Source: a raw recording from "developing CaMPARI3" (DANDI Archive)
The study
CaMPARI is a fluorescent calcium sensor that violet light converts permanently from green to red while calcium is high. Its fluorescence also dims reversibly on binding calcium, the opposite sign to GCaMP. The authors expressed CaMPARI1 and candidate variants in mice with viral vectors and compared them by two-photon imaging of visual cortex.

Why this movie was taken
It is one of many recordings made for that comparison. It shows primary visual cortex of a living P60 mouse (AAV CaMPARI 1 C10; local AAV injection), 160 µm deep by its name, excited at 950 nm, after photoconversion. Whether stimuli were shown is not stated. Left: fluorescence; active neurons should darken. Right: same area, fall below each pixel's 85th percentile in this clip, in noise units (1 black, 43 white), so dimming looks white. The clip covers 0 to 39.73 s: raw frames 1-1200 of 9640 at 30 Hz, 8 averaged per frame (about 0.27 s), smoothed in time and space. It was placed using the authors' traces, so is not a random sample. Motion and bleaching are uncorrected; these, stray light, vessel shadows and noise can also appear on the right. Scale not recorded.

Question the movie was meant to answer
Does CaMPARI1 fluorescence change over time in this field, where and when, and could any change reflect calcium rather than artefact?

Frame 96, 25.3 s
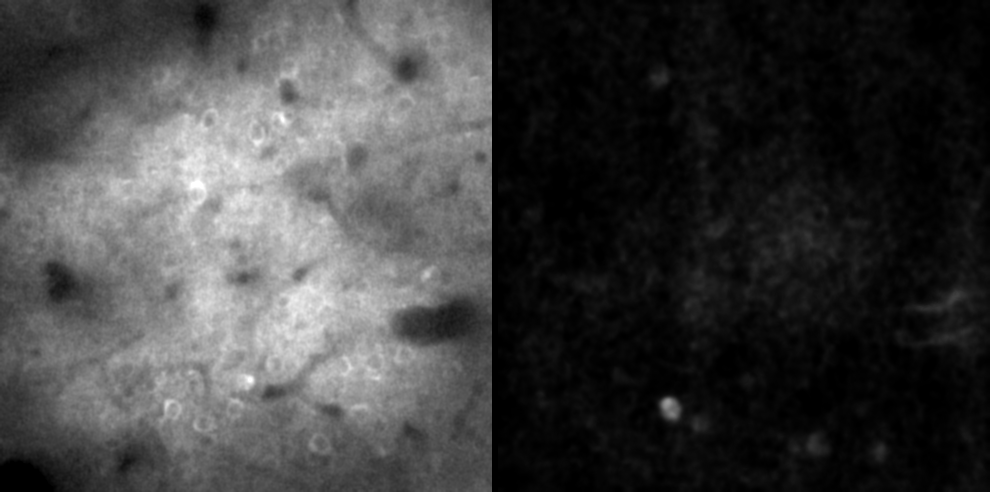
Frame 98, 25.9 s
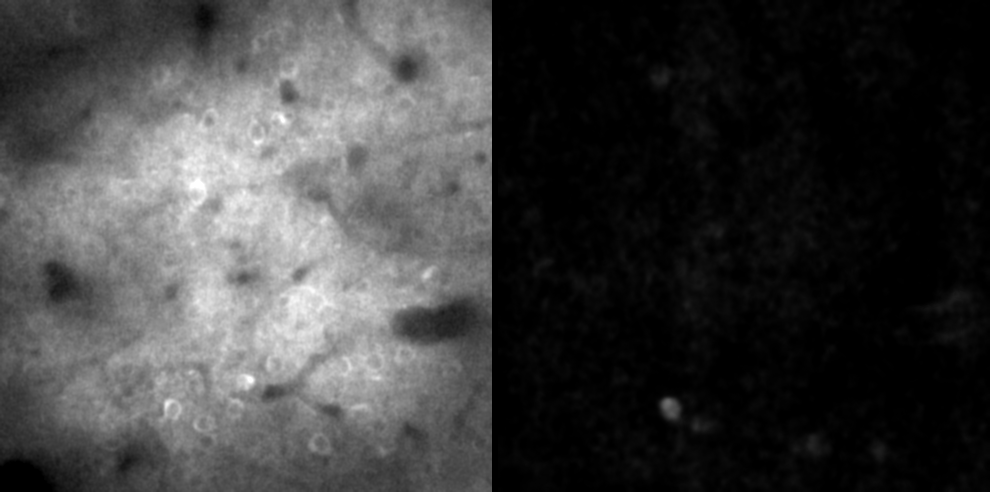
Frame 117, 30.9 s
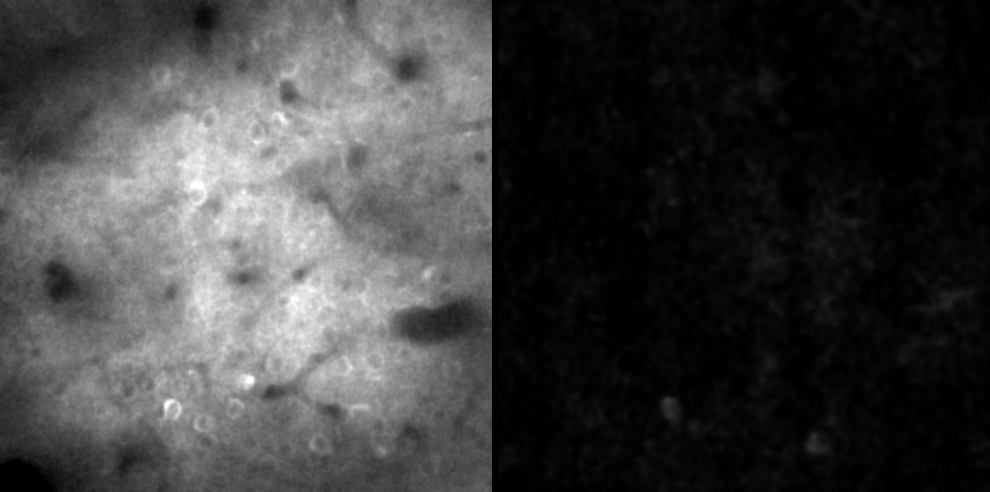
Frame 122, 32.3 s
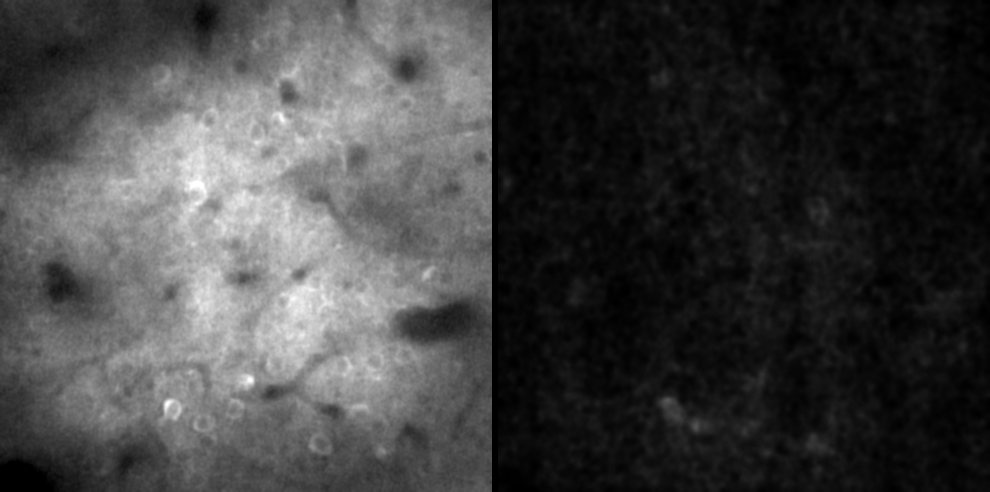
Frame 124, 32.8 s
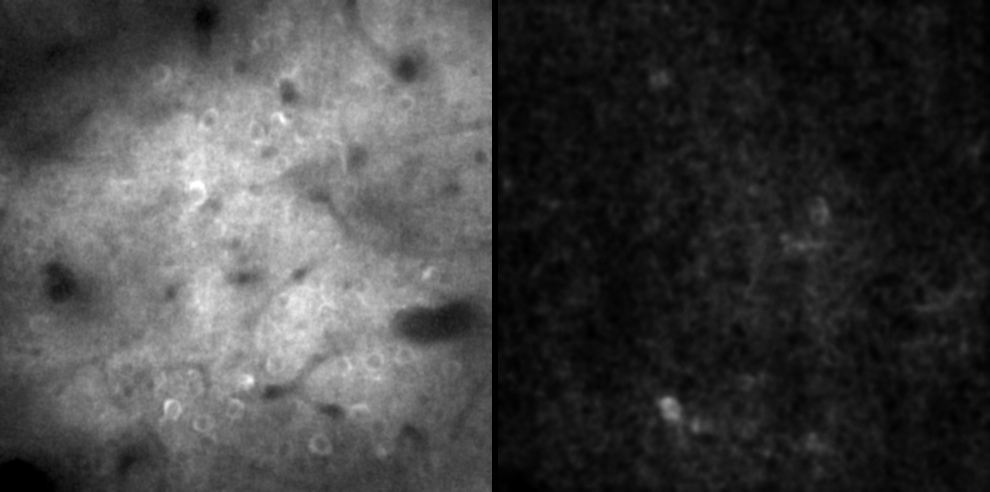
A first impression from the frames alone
One neuron recovers with two different time courses, so its long tail after the second cycle is probably not sensor kinetics. Seen: after the second cycle the neuron recovers quickly to about 11% below its surroundings by 25.9 s, then stalls near 9% until about 29 s, although tissue and vessel are back at baseline. After the third, deeper loss (about 25%) it returns steadily to about 5% within roughly 3 s, ahead of the tissue and while the vessel is still wide. Inference: slow calcium release by CaMPARI1 or a fixed clearance rate should give a similar tail each time, so renewed firing or altered calcium handling is likelier. This neuron separates best from vessel and neuropil in both directions.

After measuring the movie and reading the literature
Interrupted recovery in one visually timed cortical neuron
One mouse visual-cortex cell dims every 12 seconds, apparently with a visual stimulus, and in one of its three recoveries it stalls and dims slightly again, which is probably a small extra rise in calcium rather than slow sensor chemistry, although incomplete background removal is not excluded.

What cannot be shown comes first: there is no stimulus log, no electrical recording, and only three dips of one cell, the third cut off 3.7 s into recovery. The test that the claim needs, all events over 9640 raw frames, could not be run.

The neuron is a strong responder. It dims by 22, 24 and 27% relative to its surround at about 8-12, 20-24 and 32-36 s, without lateral drift above 0.3 px. In 6 of 6 recordings opened, from three or four mice, the field dims at a similar phase of a 12-s cycle counted from the first raw frame. A published CaMPARI1 study of V1 used 4-s gratings with 4 or 8 s grey. I infer that the dips are responses to gratings. The evidence weakens to p=0.07 without this movie and one of uncertain animal, and the file is too short for 40 such trials.

The first reader is right that recovery 2 stalls. From 27.4 to 28.8 s the cell even dims again, from -9.3 to -11.1%, in all six ring sectors. Free fits give cycle 2 a 1.2-s decay to a 7.8% floor, against 2.5-3.1 s and floors near zero in the others. The reader is wrong that the third recovery reaches 5% in 3 s: it is at -7.8% when the clip ends. Up to then it is close to cycle 2 (1.3% apart, sham SD 0.96%), and fits with a zero floor do not separate the cycles.

Sensor unbinding (0.29 per s) may slow every recovery but cannot reverse one. A common-decay model misses 3.2% at 28.3-29.3 s; an added input at 28 s removes this, and of 26 times tried 28 s helped most. Small calcium events between gratings would be ordinary: at nine high-variance sites in four other movies, 7 of 16 dips fall in mid-grey.

Much counts against certainty. Alone, the re-dip has p=0.10; against cycle 1, p=0.02 with windows chosen afterwards. Tissue falls from -2 to -6% over 27-30 s, doubling the neuropil coefficient abolishes the re-dip, and two of 14 other cells drop by over 1%. Focus measures are steady.

Renewed calcium in this cell is likeliest (about 60%), imperfect background removal next (about 25%). Firing as its source is inferred; altered calcium handling is untested and unnecessary. Post-stimulus reactivation in V1 is already described in another setting (PMC4537103). What is left as new is one small event, of low interest.

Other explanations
1. Sensor kinetics or fixed clearance alone, about 10%. For: with a zero floor, taus of 2.49-3.26 s resemble k_off. Against: passive relaxation cannot re-dim; a shared slow second component still leaves 3.0% at 28.3-29.3 s; free fits differ between cycles.
2. Incompletely removed neuropil, blood absorption or out-of-focus light, about 25%. For: tissue falls at 27-30 s; 10% of sham sites drop as much; coefficient 2 abolishes the re-dip; cells E and J drop similarly. Against: all six sectors and three annuli agree; twelve of 15 cells do not fall by 1%, and C and N rise by 1.3-1.4%.
3. Motion or focus, about 3%. Lateral shift at most 0.3 px; image sharpness 0.0357, 0.0358, 0.0360 and ring-shape correlations of C, F and H steady before, during and after. Small axial shifts are not excluded.
4. Bleaching or slow baseline loss: peaks fall 746, 646, 597. This inflates the residual but cannot produce a dip followed by recovery.
5. Altered calcium handling, about 2%: untested and not needed.

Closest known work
Nearest: PMC9871923 (opened in passages): CaMPARI1 in mouse V1, 950 nm, 30 Hz, 4-s gratings with 4 or 8 s grey; dimming during gratings. What is left as new is only one interrupted recovery in one cell. PMC6202339 (opened in passages): CaMPARI1 k_off 0.29 per s, purified protein; makes slow recovery plausible, not re-dimming. PMC4537103 (opened in passages): delayed V1 reactivation hundreds of ms after grating flashes, lasting about 2 s, in awake mice; differs in stimulus, sensor and delay (about 4 s here).

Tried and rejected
Prompt third recovery to 5%: rejected, the clip ends at -7.8%. My earlier statement that the difference is largely truncation: withdrawn, because free fits separate cycle 2 by its floor, though zero-floor fits do not. Lateral motion and focus: no evidence. Spontaneous vasomotion as pacer: less likely, since phase is shared by 6 of 6 recordings. An 8-s cycle, suggested by file length: amplitude 2 to 9.5 times smaller than at 12 s. Shared slow second decay: rms 1.25% but residual 3.0% remains. Display and processing: both panels are temporally smoothed (0.40 s), which rounds but cannot create a 1.5-s reversal; the fall panel was not used; clip selection favours large dips and does not set the phase; saturation clips only the bright state.

